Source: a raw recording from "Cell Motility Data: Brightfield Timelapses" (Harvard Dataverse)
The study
The authors embedded human lung fibroblasts (CCL-151) in 3D light-crosslinked PEG-peptide hydrogels carrying the RGDS adhesion peptide, with 0 or 10 mM of a self-assembling collagen-mimetic peptide linker (CMP1a), to test how the matrix affects cell motility.

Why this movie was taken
It is one of a set covering three gels per condition and two fields per gel, all imaged in one session. This is the 0 mM control, gel 3, field 1, at 37 C and 5% CO2. No stimulus during imaging is recorded. Grey is transmitted light (laser-scanned brightfield, 10x/0.3); there is no fluorescent marker. There are 25 frames, 30 min apart, from 0 to 12 h (about 24 to 36 h after encapsulation). Scale is 1.248 µm per pixel; the field is 639 µm wide. Each frame is a single fixed plane from a z-stack, so cells above or below it are blurred. Drift is not corrected: the whole field can shift by up to about 35 µm between frames, and focus can drift too. Motion shared by all objects is gel or stage drift, not migration. Background brightness can be uneven and change over time.

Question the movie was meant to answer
Do cells in the gel without collagen-mimetic peptide change shape or position over 12 h, and if so, how and how much, apart from drift?

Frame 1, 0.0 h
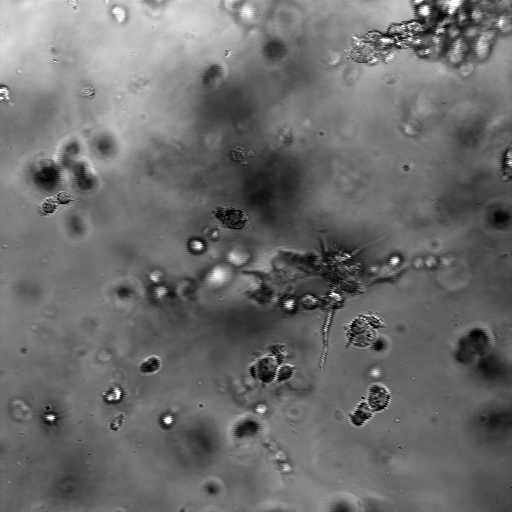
Human lung fibroblasts are sitting inside a soft synthetic mesh, roughly a day after being encapsulated as single, rounded cells. PEG itself offers nothing to grip, so the cells depend on the RGDS peptide, which integrins bind. In other 3D matrices, fibroblasts use such contacts to push out actin-driven protrusions, pull with actomyosin and advance where the mesh yields or is cut by proteases. This control gel lacks the self-assembling collagen-mimetic linker, so the movie asks how far the cells spread or travel in the base network.

At the start, spreading is very uneven. Most in-focus cells, about 20 to 30 µm across, remain compact, alone or in pairs and small clumps, some with ragged, blebby-looking margins. Near the centre, a multicellular cluster has already broken out of the rounded state: it bears several spikes and one thin, straight process about 80 µm long, so at least some cells can extend into, or along a weakness in, this gel. A dense aggregate near one edge probably reflects incomplete dispersal at encapsulation, though later clustering is possible. The small, highly refractile spheres may be dead cells or debris; without a viability marker I cannot tell. Dark blurs are mostly cells at other depths. Motility cannot be judged yet.

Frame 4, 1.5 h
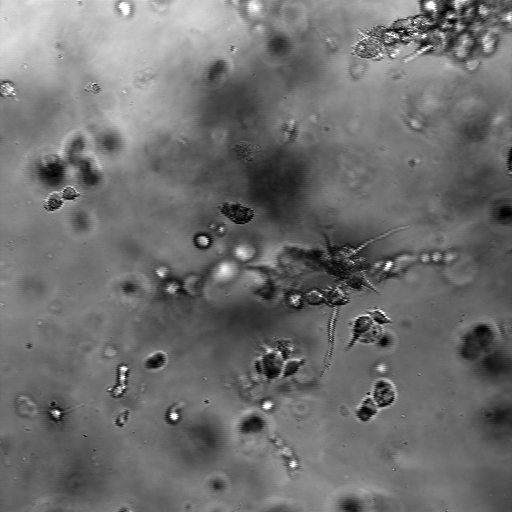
The fibroblasts are probing the gel with new and longer protrusions, while almost all bodies stay put apart from a shared drift of roughly 10 µm. Relative to that drift, the central cluster's long process and its spike facing the beaded row of cells each gain about 15 µm. A second spike appears to lengthen too, though sharper focus may contribute. In the neighbouring clumps, one cell tapers to a point and another lengthens its spike. A compact cell farther off stretches into a rod about 40 µm long, mostly in the last half hour. At the dense aggregate's margin, a slender rod appears from 1.0 h and is about 35 µm long by 1.5 h, probably a cell starting to slide out, though it may partly be coming into focus.

This pattern probably reflects actin polymerisation pushing slender tips forward while RGD-bound integrins anchor them. Moving the bulky nucleus would need more traction or a wider path through the mesh, and no cell body has clearly done so yet. Other compact cells, including a touching pair, barely change. One bright, refractile body bears a thin process about 30 µm long, faint at the start and clearer now, so my earlier suggestion of death or debris probably does not fit all of these objects.

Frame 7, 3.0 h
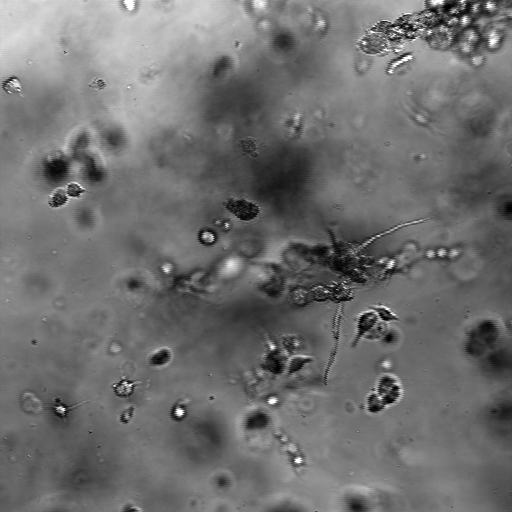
One fibroblast now appears to crawl, while most others keep extending protrusions around stationary bodies. A rod-shaped cell beside the dense aggregate emerges from its margin: the leading end advances first, then the rear shortens sharply in the last half hour. After subtracting drift, the cell has moved roughly 30 to 35 µm, although overlap with the aggregate makes its starting rear hard to place. This sequence suggests front adhesion followed by actomyosin-driven rear release, perhaps along the aggregate's gel boundary or an existing gap.

The central cluster's two long processes gain roughly 15 to 20 µm more, so their growth is sustained. Another spike, pointing toward the neighbouring clump, disappears by 2.5 h, through retraction or by leaving the focal plane.

The compact cell that stretched into a rod by 1.5 h rounds up by 2.0 h, then bears fine projections. That earlier elongation was therefore transient, probably because contraction overcame weak adhesions; the gel allows extension without necessarily stabilising it.

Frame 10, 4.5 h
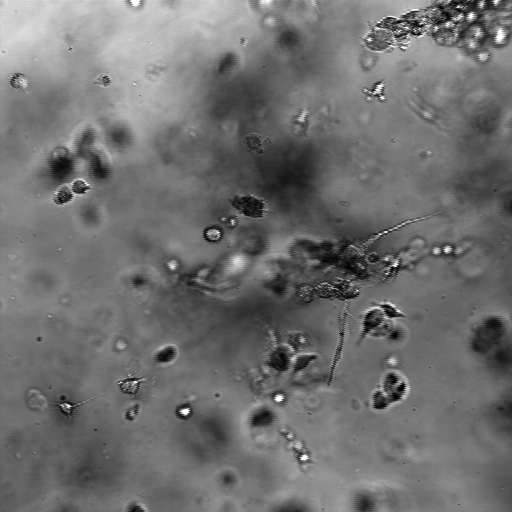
The cell that left the dense aggregate keeps migrating, now farther into the gel. After subtracting drift of about 8 µm, its centre moves roughly 55 µm, confirming whole-cell translocation. It slows from about 25 to 12 µm per half hour as it shortens from a rod to a compact oval, then becomes a multi-pointed body. This probably reflects loss of a single dominant front, with competing protrusions sampling new directions. Such speed is high for a fibroblast that must cut through a dense mesh, so a gap or weak seam is plausible; moving away from the aggregate weakens my boundary explanation.

Other cells only reshape around fixed bodies. The central cluster's long process on the side away from the beaded row gains little, about 5 µm, while its base thins to fine threads; it may be a slender cell with its own body rather than an extension of the cluster. The other process adds roughly 13 µm. The refractile cell's thin process stands out more sharply but keeps its length of about 30 µm, so it is stable rather than growing.

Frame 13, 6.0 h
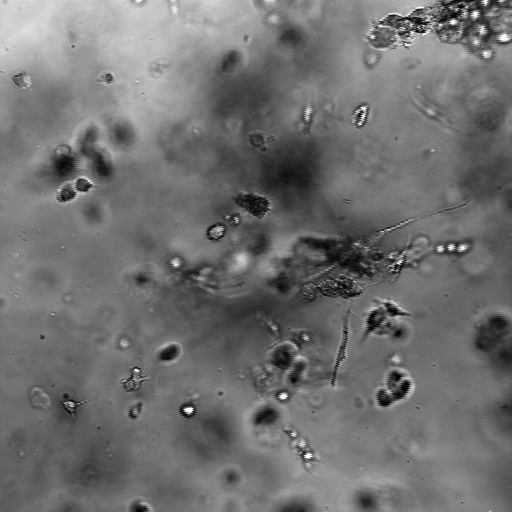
The migrating fibroblast pauses, repolarises and sets off again. After subtracting about 5 µm of drift, it barely advances by 5.0 h (roughly 5 µm) while multi-pointed, then becomes rod-like and covers about 20 and then 15 µm per half hour, ending as a compact oval. This supports competing fronts slowing it: one front probably wins, the rival protrusions retract, and actomyosin pulls the body forward.

In the neighbouring clump a second cell starts to move. It loses its pointed tip after 5.0 h, swings into a blunt rod, and by 6.0 h its bulk has shifted a little over 20 µm out from beside its larger neighbour. A formed tip can therefore be withdrawn and the whole cell redirected. Part of that shift is the change of shape, so I cannot yet call it sustained migration.

The central cluster stays put. Its long process passing the beaded row gains about 30 µm and thins, and a straight line lengthens step by step on the opposite flank, probably a second protrusion. The other long process hardly lengthens but develops a swelling along its shaft, perhaps cytoplasm moving outward; it could instead be a slender cell's body. Another cell raises a new lobe between 5.5 and 6.0 h. The touching pair remains compact.

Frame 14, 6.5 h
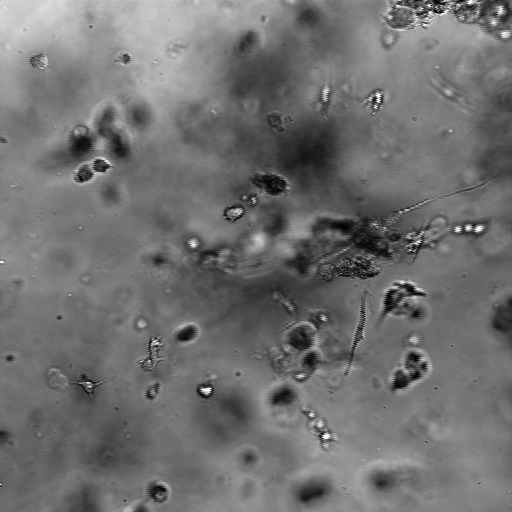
The fibroblasts keep remodelling their protrusions while most bodies stay anchored; the roughly 32 µm shift shared by the whole field is drift. The migrating cell stalls again: after that subtraction it advances only about 6 µm, against 15 to 20 µm per half hour before, and its smooth oval outline turns ragged. This second slowdown with loss of a clean shape fits a stop-and-go cycle in which a dominant front must be rebuilt.

The blunt rod in the clump rounds up and moves about 8 µm farther from its larger neighbour, continuing the same course, so it is probably a second migrating cell. It now overlaps a bright sphere, perhaps touching it, perhaps only in projection.

The central cluster's process passing the beaded row gains about 15 µm more. The other long process gains about 10 µm at its tip, but its swelling stays in place, which weakens my suggestion of outward-moving cytoplasm and leaves a slender cell's body as a good alternative.

The small refractile cell with the thin process now bears a distinct second arm on its opposite side and a short third point, becoming star-shaped, so adhesions probably pull in several directions without net travel. A neighbouring lobed cell stretches by about 15 µm. The once smooth refractile sphere near the dark compact cell also turns ragged, another sign that refractility does not mean death.

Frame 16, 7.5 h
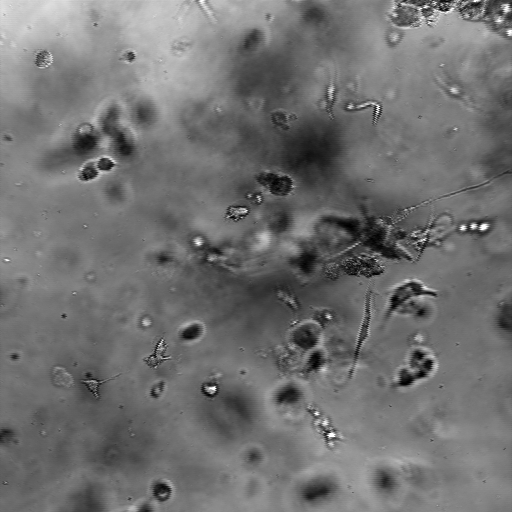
The migrating fibroblast ends its stall by elongating along two directions at once. By 7.0 h its ragged body sends out a side arm, which reaches about 35 to 40 µm by 7.5 h; the body meanwhile narrows into a second arm, leaving the cell bent almost at a right angle. Two fronts are probably competing, or the cell is following a bent gap in the gel; rear release has not yet settled its direction.

Another mobile cell, or its leading process, enters from beyond the field, advancing roughly 20 µm in the last half hour against the small shared drift. The cell that left its place in the clump now pauses, its bulk moving less than 5 µm. Motility is therefore probably not unique to one fibroblast, and it is intermittent.

The central cluster stays anchored but extends a new pointed protrusion toward the neighbouring slender strand, while its longest process grows out of view. The star-shaped cell draws its newer arm back to a short corner and becomes triangular, its third point lengthening slightly, so the arms are not equally stable. The touching pair remains compact.

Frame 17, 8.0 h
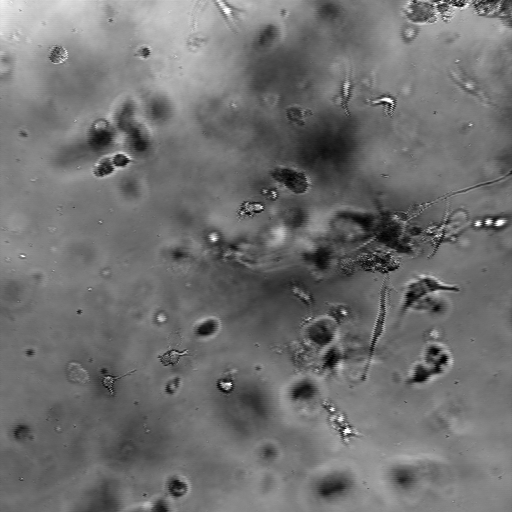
The fibroblasts mostly withdraw and redirect protrusions this half hour, after subtracting a shared drift of about 20 µm. The bent migrating cell shortens both arms, by roughly 10 µm and 6 µm, and gathers its bulk at the bend. Neither front has won. Actomyosin contraction probably pulled both back because neither had anchored firmly, so the cell gains almost no ground.

The cell entering from the field's edge moves further in, its tip advancing about 15 µm. A thicker part, probably its body, now follows and a short side branch appears, making whole-cell migration more likely than lengthening of a process alone.

The central cluster's new pointed protrusion toward the slender strand shrinks to a short stub, by retraction or focus loss, so it has not yet held. The long process remains. The lobed cell near the star-shaped one withdraws its tall lobe, leaving the sideways arm it already had around a nearly fixed body. The triangular cell likewise loses its last trace of the newer arm and rounds toward its remaining tail and thin process. The arched cell's spike gains about 8 µm instead. The touching pair stays compact.

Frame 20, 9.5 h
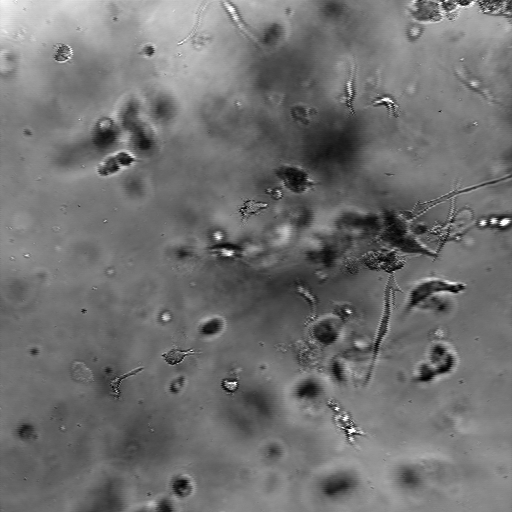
The fibroblasts fill out several thin protrusions this interval, while the first migrating cell stays stalled. After subtracting about 6 µm of drift, that cell gains almost no ground: its arms lengthen by 9.0 h, then partly shorten, leaving it bent. A failed choice between two fronts still fits. The cell that left its place in the clump moves on by roughly 18 µm, blurring as it goes, so it is probably also changing depth.

The central cluster regrows its protrusion toward the slender strand by 8.5 h, and it is a broad wedge reaching the strand, at least in projection, through 9.5 h. The strand itself lengthens by about 25 µm and crosses the cluster's longest process by 9.0 h, while that process begins to widen near its base. The arched cell's spike shortens, then returns thicker; the formerly triangular cell's thin process also thickens while its body narrows. Cytoplasm probably follows once adhesions hold, a likely step before nuclear movement.

The cell entering from the field's edge extends its tip by roughly 30 µm, but its thick part barely advances, so whole-cell migration is less certain. A separate thin process nearby lengthens similarly. Even the touching pair changes: one cell narrows, drawing the pair into a longer outline, and the other extends a fine process about 15 µm long.

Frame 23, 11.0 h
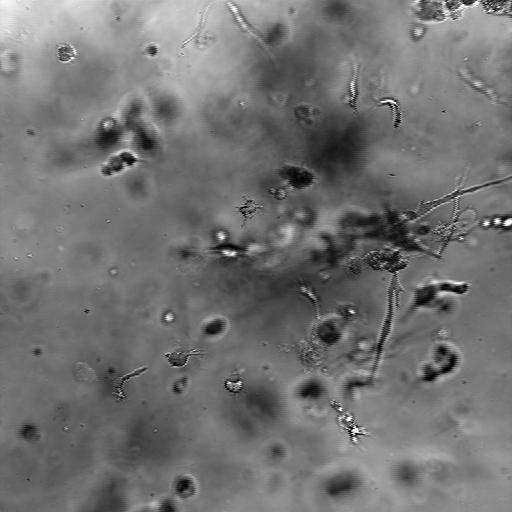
The first migrating fibroblast appears to be resolving its two-front stall. After subtracting about 4 µm of drift, one arm gains roughly 12 µm while the other shortens slightly, turning the bend into a hook. One front is probably out-competing the other, but its bulk has shifted only about 8 µm, so full rear release has yet to follow.

The fibroblast that left its place in the clump keeps travelling, turning and moving about 25 µm to meet the tip of a long process near 10.5 h. It is out of focus, so the meeting may be only in projection, but its bulk is now roughly 60 µm from where it sat at 5.0 h. It is therefore a second cell that moves as a whole.

The central cluster keeps a thin link reaching the slender strand, but the wedge behind it narrows after 10.0 h, and the straight line on its opposite flank is gone by then, by retraction or focus loss. Cytoplasmic filling can be reversible, which weakens my 9.5 h idea that it signals lasting adhesion. The strand still grows, by about 15 to 20 µm. The cell entering from the field's edge still creeps inward, its faint tip leading.

Elsewhere, a ragged elongated cell draws in and bears fine radiating spikes, either new filopodia or retraction fibres left by contraction. Most compact cells remain unchanged.

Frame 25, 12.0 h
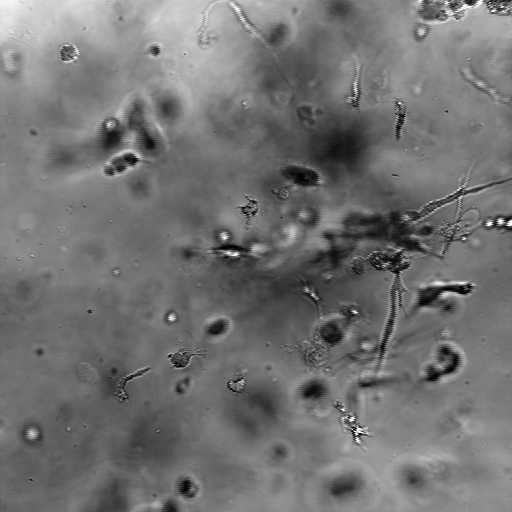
The first migrating fibroblast finally breaks its stall by withdrawing its losing arm. After subtracting about 4 µm of drift, its winning front has advanced roughly 16 µm. The other arm shortens by 11.5 h and is gone by 12.0 h, leaving a straight rod whose centre has moved about 15 µm. This supports front competition ended by actomyosin-driven retraction.

The second migrating cell, still out of focus, stretches past the long process's tip, so their meeting was no lasting end-to-end contact and may be only projection. The cell entering at the field's edge extends its faint tip by about 30 µm, while the neighbouring thin process shifts and curls. Both now seem to join in one arch, so they may be two arms of one cell, correcting my treating them as separate.

The central cluster's longest process is now a tube about 10 µm wide near its base, where it was a thin line at 6.0 h. Cytoplasm, or a cell body, is probably moving into it, so this filling has lasted while the wedge's did not. The ragged cell loses most of its radiating spikes but keeps one long fibre. Over 12 h, many cells reshape in this gel, but few visibly travel, and those do so intermittently.

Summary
Lung fibroblasts, probably held by RGD-bound integrins, mainly reshape around anchored bodies in this gel, and few travel. At 0 h most are compact, while one multicellular cluster already has a process about 80 µm long. By 4.5 h its long processes have grown, and by 9.5 h one is about 145 µm long and another runs out of view; the cluster's main mass stays put. The latter process widens to about 10 µm near its base by 12.0 h, and a slender strand beside the cluster doubles to about 130 µm after 6.0 h. Actin assembly probably drives the tips, and contraction withdraws tips that fail to anchor. Small cells gain and lose arms, as the star-shaped cell did after 6.5 h.

One fibroblast emerges from the dense aggregate from 1.0 h, is clear of it by 3.0 h and migrates intermittently: fast as a rod, stalled around 5.0 h and 6.5 h, then bent between two fronts from 7.5 h. It straightens by 12.0 h after losing one arm. A second, in the clump below the cluster's long process, loses its pointed tip after 5.0 h and leaves its place, drifting out of focus as it moves. From 7.0 h another, apparently arched cell extends in from the field's edge, but whether its body advances is unclear. Most other compact cells barely change.

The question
Partly. Yes, cells without the collagen-mimetic peptide change shape, and at least two change position. Shared drift totals about 98 µm and is the same in all parts of the field. After subtracting it, the first migrating fibroblast is about 80 µm farther on at 12.0 h than at 4.5 h, and roughly 150 µm from the aggregate margin, with an uncertain start. The clump cell ends roughly 60 to 65 µm from its 5.0 h place, less exactly because it is blurred. Most bodies show little clear net travel. Comparing 0, 4.5 and 9.5 h shows protrusion growth; 6.5, 9.5 and 12.0 h show the first cell's turn and recovery; 5.0, 6.0, 9.5 and 11.0 h show the clump cell's path. One plane misses movement in depth and can mistake focus changes for growth. A single field cannot give a motile fraction or show the peptide's effect.

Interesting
1. The first migrating cell stalls when it has several fronts and moves at up to about 25 µm per half hour when rod-like. Competing protrusions are known to slow mesenchymal cells [PMC9395190]; here front competition may set the speed, though a bent gap could do the same. Moderate confidence in the pattern, low in the cause. Test with live actin and myosin reporters, embedded beads and protease or myosin inhibitors.

2. Round, refractile bodies can be live cells: one has a faint process at 0 h and is star-shaped by 6.5 h, and a smooth sphere is ragged from 6.5 h. They may be late-spreading cells, so refractility would be a poor sign of death. Fairly confident of the shape change. Test with viability dye, cell tracking and an RGD-null gel.

3. The cluster's processes exceed 120 µm without its main mass following, and filling of its wedge reverses. Nuclear confinement may limit travel, or the cells may hold one another. Alternatively, some processes may be slender cells leaving: one has a thread-thin base and a swelling along its shaft, and in the other field of this gel a similar process comes free as a separate rod. Low confidence. Test with nuclear labels, z-stacks, more degradable gels and cadherin blocking.

